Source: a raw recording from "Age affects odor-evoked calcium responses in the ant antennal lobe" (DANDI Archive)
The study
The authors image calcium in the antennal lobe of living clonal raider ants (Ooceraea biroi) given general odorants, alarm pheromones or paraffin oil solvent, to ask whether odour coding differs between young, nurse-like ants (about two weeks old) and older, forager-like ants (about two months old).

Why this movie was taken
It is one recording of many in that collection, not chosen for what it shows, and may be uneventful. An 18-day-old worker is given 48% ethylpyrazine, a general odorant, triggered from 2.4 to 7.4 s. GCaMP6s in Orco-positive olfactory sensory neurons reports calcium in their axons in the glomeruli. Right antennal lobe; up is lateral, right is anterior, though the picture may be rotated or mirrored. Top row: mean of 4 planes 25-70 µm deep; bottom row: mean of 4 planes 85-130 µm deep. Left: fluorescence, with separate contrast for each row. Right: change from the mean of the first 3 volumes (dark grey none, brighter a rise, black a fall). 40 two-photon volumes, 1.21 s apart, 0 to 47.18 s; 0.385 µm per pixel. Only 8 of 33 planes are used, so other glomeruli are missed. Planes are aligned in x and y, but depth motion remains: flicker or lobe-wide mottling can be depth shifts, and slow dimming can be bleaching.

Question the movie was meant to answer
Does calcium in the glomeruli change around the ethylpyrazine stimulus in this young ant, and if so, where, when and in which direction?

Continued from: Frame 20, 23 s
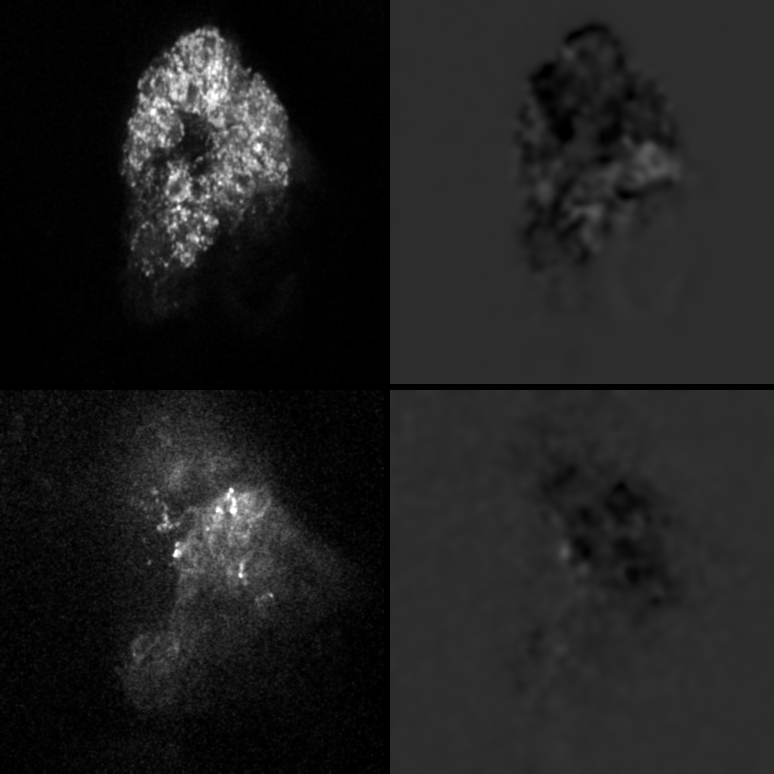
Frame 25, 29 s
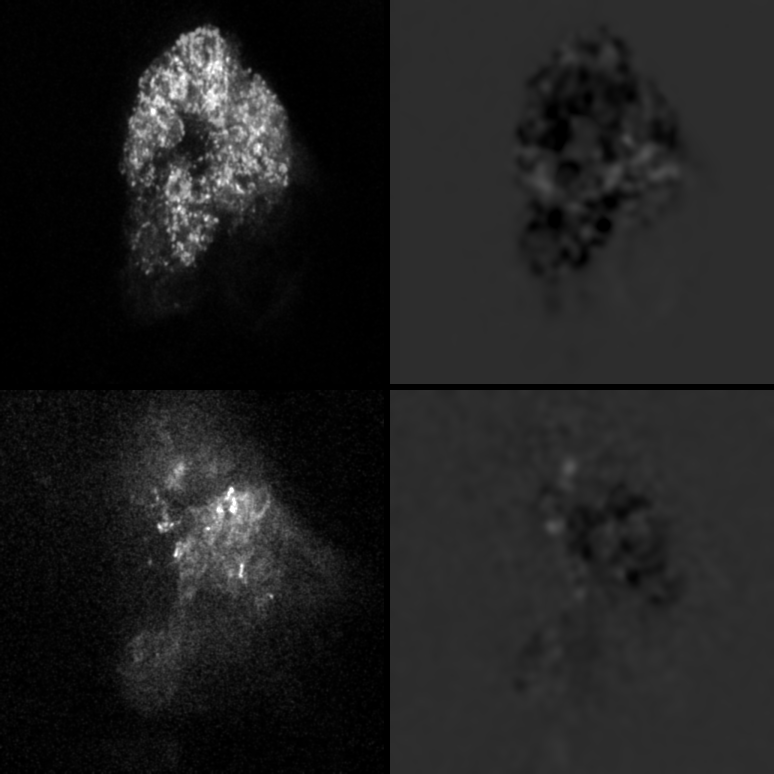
The anterior-medial sensory axons stay raised but their calcium has begun a slow decay, about 22 s after the ethylpyrazine pulse. Relative to the lobe, the patch falls from about 32% at 25 s to 24% at 29 s, and becomes more broken, although the shallower lobe is similarly sliced in both. Bleaching should dim neighbouring axons too, so it is a weaker explanation than input that is running down. Both the long hold and the slow fall suggest that odour lingers or that receptor neurons keep firing.

The lobe itself probably keeps moving back and forth in depth. Beside the notch, terminals are raised at 23 s, largely give way to compact falls by 25 s, return strongest at 28 s and are lost again at 29 s. The posterior rise does roughly the opposite, fading when the notch fills. Such repeated, opposed swings fit a tilting or shifting slice better than alternating excitation and inhibition. In the deeper lobe the medial cluster blurs while two small posterior rises appear, probably axon endings entering focus.

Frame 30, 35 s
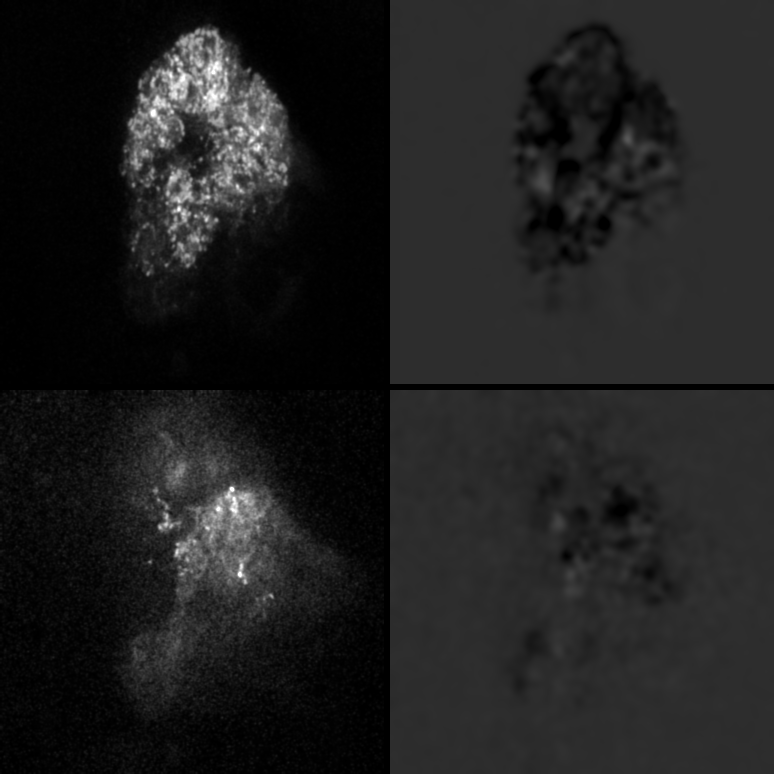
The antennal lobe has probably swung in depth twice more, while calcium in its anterior-medial axons continues to run down, almost 28 s after the ethylpyrazine pulse. The patch strengthens as a mesh at 33 to 34 s and weakens again, but that is depth: by 35 s the lobe is sliced much as at 23 s, and the rise relative to the lobe has halved, from about 32% to 16%. A slow decay therefore lies beneath the swings.

A deep posterior-lateral spot, one of the two that appeared at 29 s, behaves differently. It nearly fades at 31 s, becomes the strongest deep rise at 33 and 34 s, then vanishes within one volume. Alone it might pass for a recruited glomerulus, but it brightens as the notch falls deepen and fades as they ease, so tissue entering the slice explains both.

By 35 s the axon swellings have changed shape, a beaded axon has sharpened posteriorly, and a thin fall traces the shallower lobe's lateral border. A rim-shaped loss suggests a displaced surface, not inhibited axons.

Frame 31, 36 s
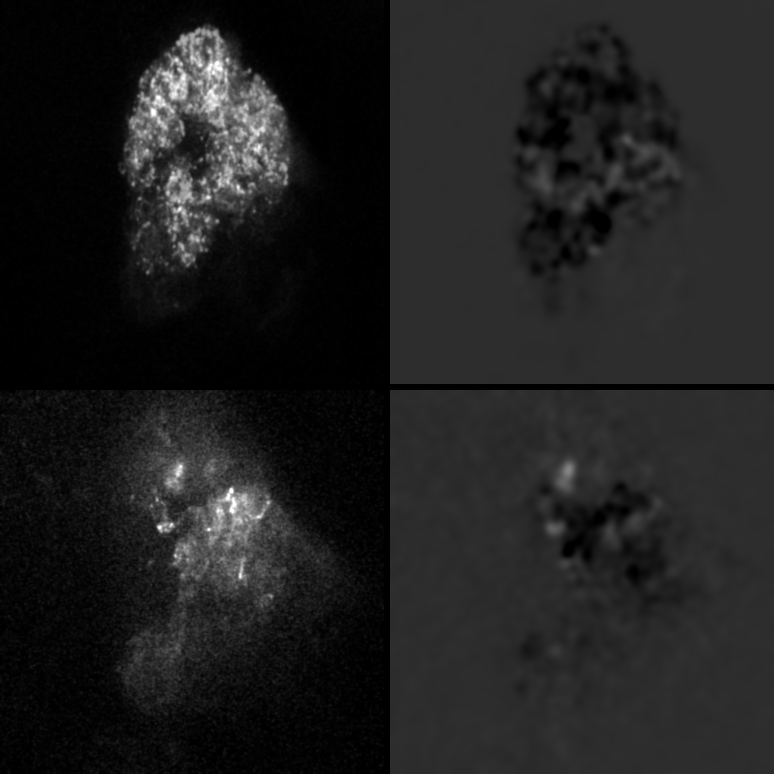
The antennal lobe has probably swung part of the way back towards its 33 to 34 s depth, and its sensory axons give no sign of new ethylpyrazine input about 29 s after the pulse. The deep posterior-lateral spot returns within one volume as the strongest deep rise while the notch falls deepen, repeating the pairing that argued against recruitment at 35 s.

The axons themselves look re-sliced. The swelling at the lobe's posterior edge changes from a beaded streak to a compact cluster, the bright beads within the main neuropil become a thin line, and a curved fibre appears along one deep glomerulus's rim. The falls between these structures merge into a band, as expected when labelled endings leave the slice.

In the shallower lobe, the thin lateral border fall breaks up and the anterior-medial rise again spreads as a mesh. The mesh shape follows the slice, but the strength still declines: the axons are about 19% up relative to the lobe, against 24% at 29 s in a similar slice, so the earlier response is fading.

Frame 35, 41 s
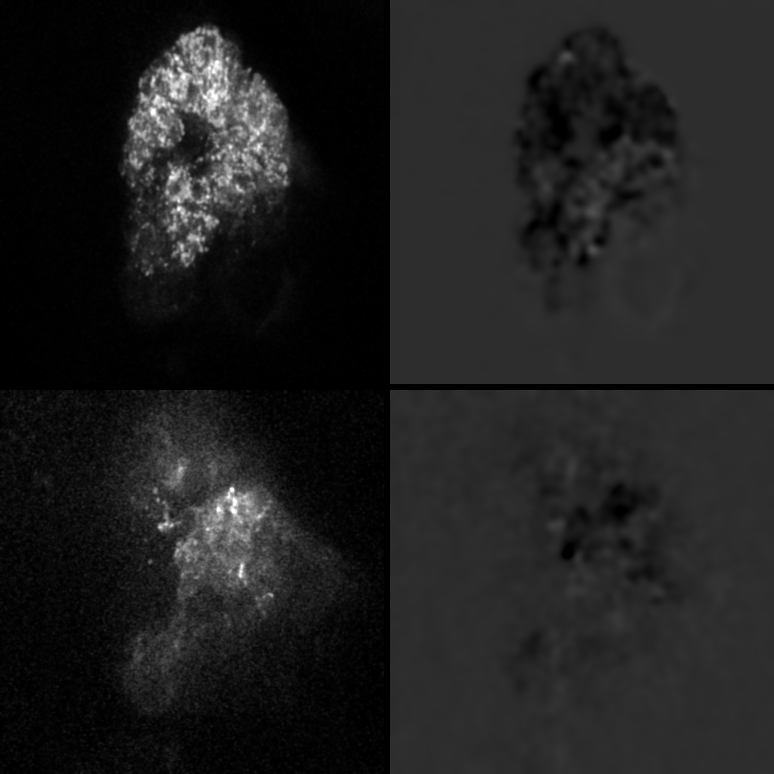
The antennal lobe has probably settled at one depth from 38 to 40 s and then jumped, and its sensory axons show no new ethylpyrazine response some 34 s after the pulse. From 36 to 40 s the notch and tapered medial end lose more labelled terminals, while the deep posterior-lateral spot stays raised, strongest at 38 s. By 41 s, within one volume, terminals refill much of the notch, the spot nearly disappears and the curved fibre along the deep glomerular rim is largely lost. Glomerular rings sharpen, and the faint border beyond the anterior-medial edge returns, so different tissue has entered the planes.

The spot shows that a held depth can keep a patch of axons bright for several volumes, so persistence alone would not prove a response; comparing similar slices is the safer test. By that test the anterior-medial axons are still fading. Their rise shrinks to fragments with this jump, but it is also lower than at 35 s in a similar slice, about 10% relative to the lobe against 16%.

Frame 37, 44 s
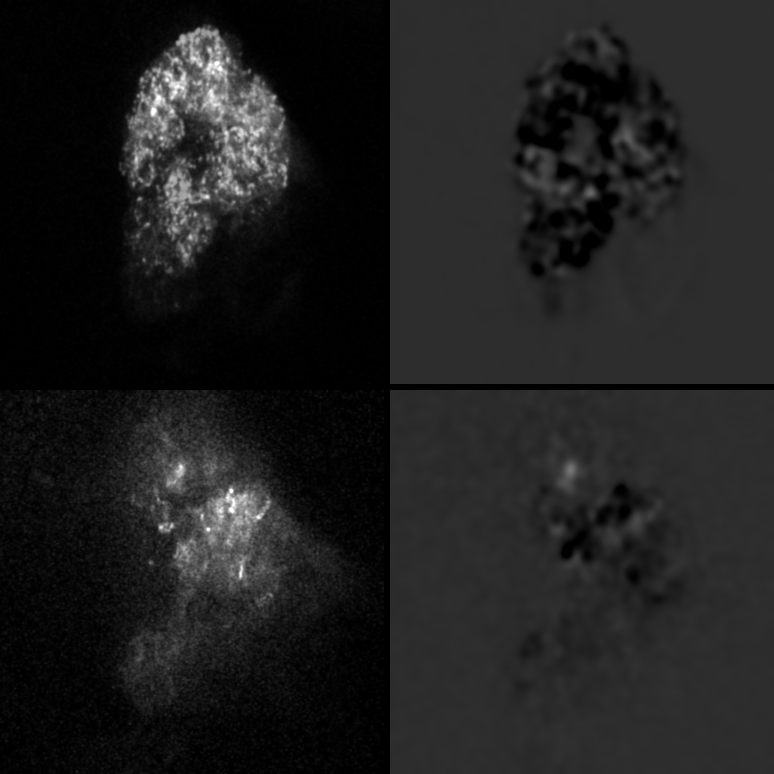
The antennal lobe has probably slipped back towards its 38 to 40 s depth, and the sensory axons give no new sign of ethylpyrazine input about 36 s after the pulse. The return starts small at 42 s, when the border beyond the anterior-medial edge weakens and the deep posterior-lateral spot reappears faintly. It finishes abruptly by 44 s: the notch and tapered medial end lose labelled terminals, glomerular rings blur, the posterior rise widens into an arc, and the deep spot and curved rim fibre sharpen again.

Strong falls now also thread between small rises through the lateral glomeruli around the core. Bleaching would dim them gradually, and presynaptic inhibition would not restore the same deep fibres, so re-slicing explains this best.

The anterior-medial rise regains its mesh after shrinking at 41 s, which is a depth effect and not fresh input. It comes back slightly weaker than at 38 to 40 s, about 21% relative to the lobe instead of 24 to 25%, as a response still fading would.

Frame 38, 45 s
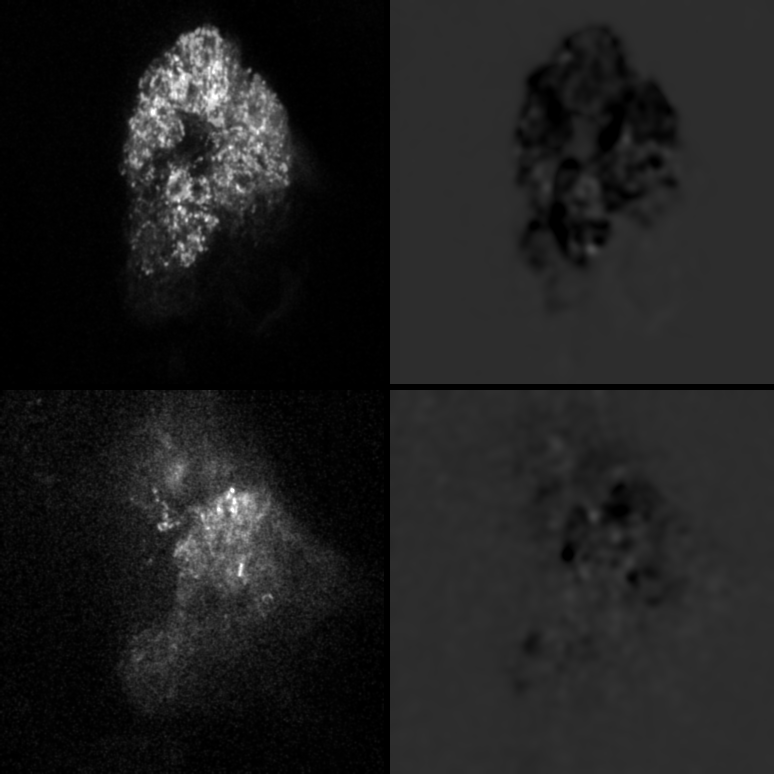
The antennal lobe has probably jumped again within one volume, back to a depth like that at 41 s, and its sensory axons show no new ethylpyrazine response about 37 s after the pulse. Glomerular rings sharpen, the posterior rise disappears, and part of the notch refills with terminals as the faint border beyond the anterior-medial edge returns. In the deeper lobe, the posterior-lateral spot blurs to near baseline and the curved rim fibre is largely lost, the same grouping as in the earlier jump.

The anterior-medial axons lose almost all their visible rise, leaving a thin streak among falls. Allowing for the general dimming, they remain about 9% up relative to the lobe, much as at 41 s and well below the 32% seen in a broadly similar slice at 23 s. The response has therefore largely decayed. Smooth falls now cover most lateral and anterior glomeruli; the slow lobe-wide loss, about 15% by now, fits bleaching, perhaps with depth drift. A fall this broad is not evidence of odour-specific inhibition.

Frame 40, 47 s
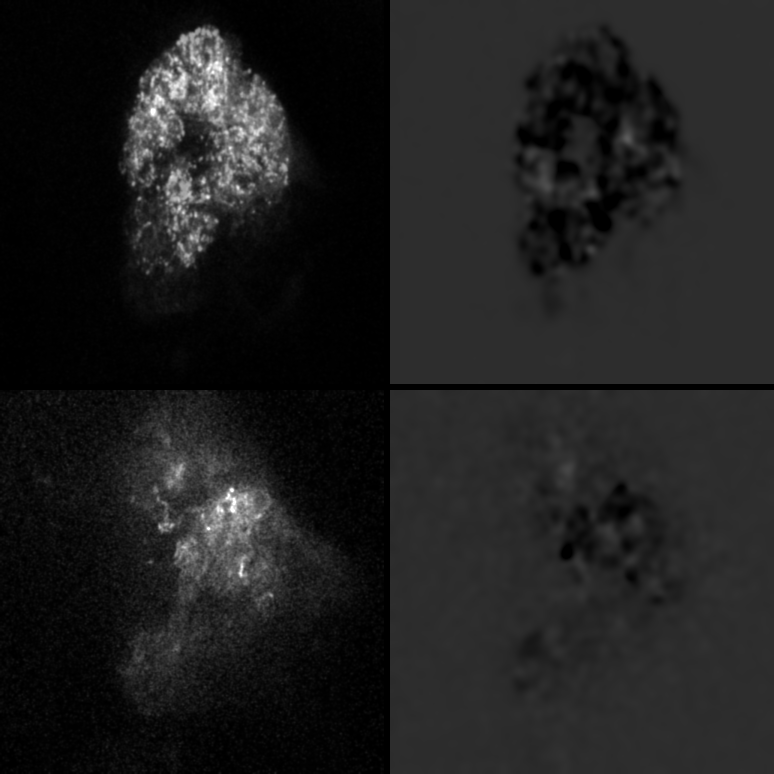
The antennal lobe has probably begun sliding back towards its 44 s depth as the recording ends, and its sensory axons show no new ethylpyrazine response about 40 s after the pulse. The return is stepwise: at 46 s the posterior rise and the deep posterior-lateral spot reappear and the border beyond the anterior-medial edge weakens. By 47 s the posterior rise widens, the notch loses terminals to deep falls, and smooth lateral falls break into blotches. The deep spot eases slightly while deep glomerular rims sharpen, so this is not an exact repeat of the earlier slice.

The anterior-medial axons regain only faint specks and a small inward spot. They are about 11% up relative to the lobe, close to the 6 to 7% these axons showed in similar slices before the response, so their calcium has nearly returned to baseline.

Overall, this ant gives one probable ethylpyrazine response in the sampled glomeruli: a rise in the anterior-medial axons that begins near 10 s, holds to about 25 s and then decays slowly. Depth swings alter its shape but do not account for its time course. Weak responses, or responses in unsampled glomeruli, could have been missed.

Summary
In insects generally, olfactory sensory neurons carry odour-evoked spikes from the antenna into antennal lobe glomeruli, where calcium entry triggers transmitter release onto projection neurons and local interneurons. GCaMP6s here reports calcium in these Orco-positive axons, so it shows input to the lobe, not its output. At 0 to 2 s, terminals filled the shallower glomeruli with basal signal around a core poor in labelled endings. During ethylpyrazine (2.4 to 7.4 s), no glomerulus clearly gained calcium; scattered falls deepened instead, probably through movement in depth. Between about 8.5 and 9.7 s, axons at the shallower lobe's anterior-medial edge became brighter across a patch one or two glomeruli wide. Relative to the rest of the lobe they reached 33 to 37% above baseline by 11 to 16 s, held near that level to about 25 s, and decayed to about 10% by 45 to 47 s. The lobe meanwhile jumped repeatedly between a few depths, which changed the patch's outline, but similar slices compared with one another show the same rise and slow decay.

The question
Probably yes, in one place: calcium rises in axons at the anterior-medial edge of the shallower lobe, starting about 6 to 7 s after the trigger began and 1 to 2 s after it ended. Movement does not explain it, because the 10 s slice matches the 6 s slice across the rest of the lobe while only this patch is clearly brighter. A patch at a similar anterior site also rises, at about 8 to 11 s, in a second ethylpyrazine trial of this ant and in two other young ants. It does not in an older ant given paraffin oil; alarm pheromone in this same ant instead raises a posterior-lateral site. Slow odour delivery probably explains the delay, and lingering odour or prolonged firing the slow decay; an off-response is less likely but not excluded. Falls near the notch, the posterior rise and the deep posterior-lateral spot follow depth and are not reliable responses. The deep swelling that brightens at 10 s is not reliable either, since a similar one rises with paraffin oil. Weak responses and unsampled glomeruli remain open; the solvent recording is from an older ant, and one young ant cannot test age.

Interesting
First, many shallower glomeruli have bright rims and dimmer centres. Sensory terminals may concentrate in an outer layer, as described for honeybee receptor axons (PMC4148592), leaving inner neuropil to other neurons. I am moderately confident; co-labelling sensory axons and projection neurons in fixed brains would test it.

Second, the anterior-medial axons stay active long after the valve should have closed. Odour may cling to the antenna or tubing, or these receptor neurons may fire on after binding ethylpyrazine. I am fairly sure of the slow decay but not of its cause; a photoionisation detector at the antenna, weaker doses and shorter pulses would separate the two.

Third, the brain seems to shift in jumps between recurring depths, sometimes holding for several volumes (38 to 40 s). Muscle contractions or haemolymph pumping could drive this. I am fairly sure of movement, but its cause and any link to odour are guesses. Filming the ant during imaging, with solvent controls and a calcium-insensitive marker, would test both.

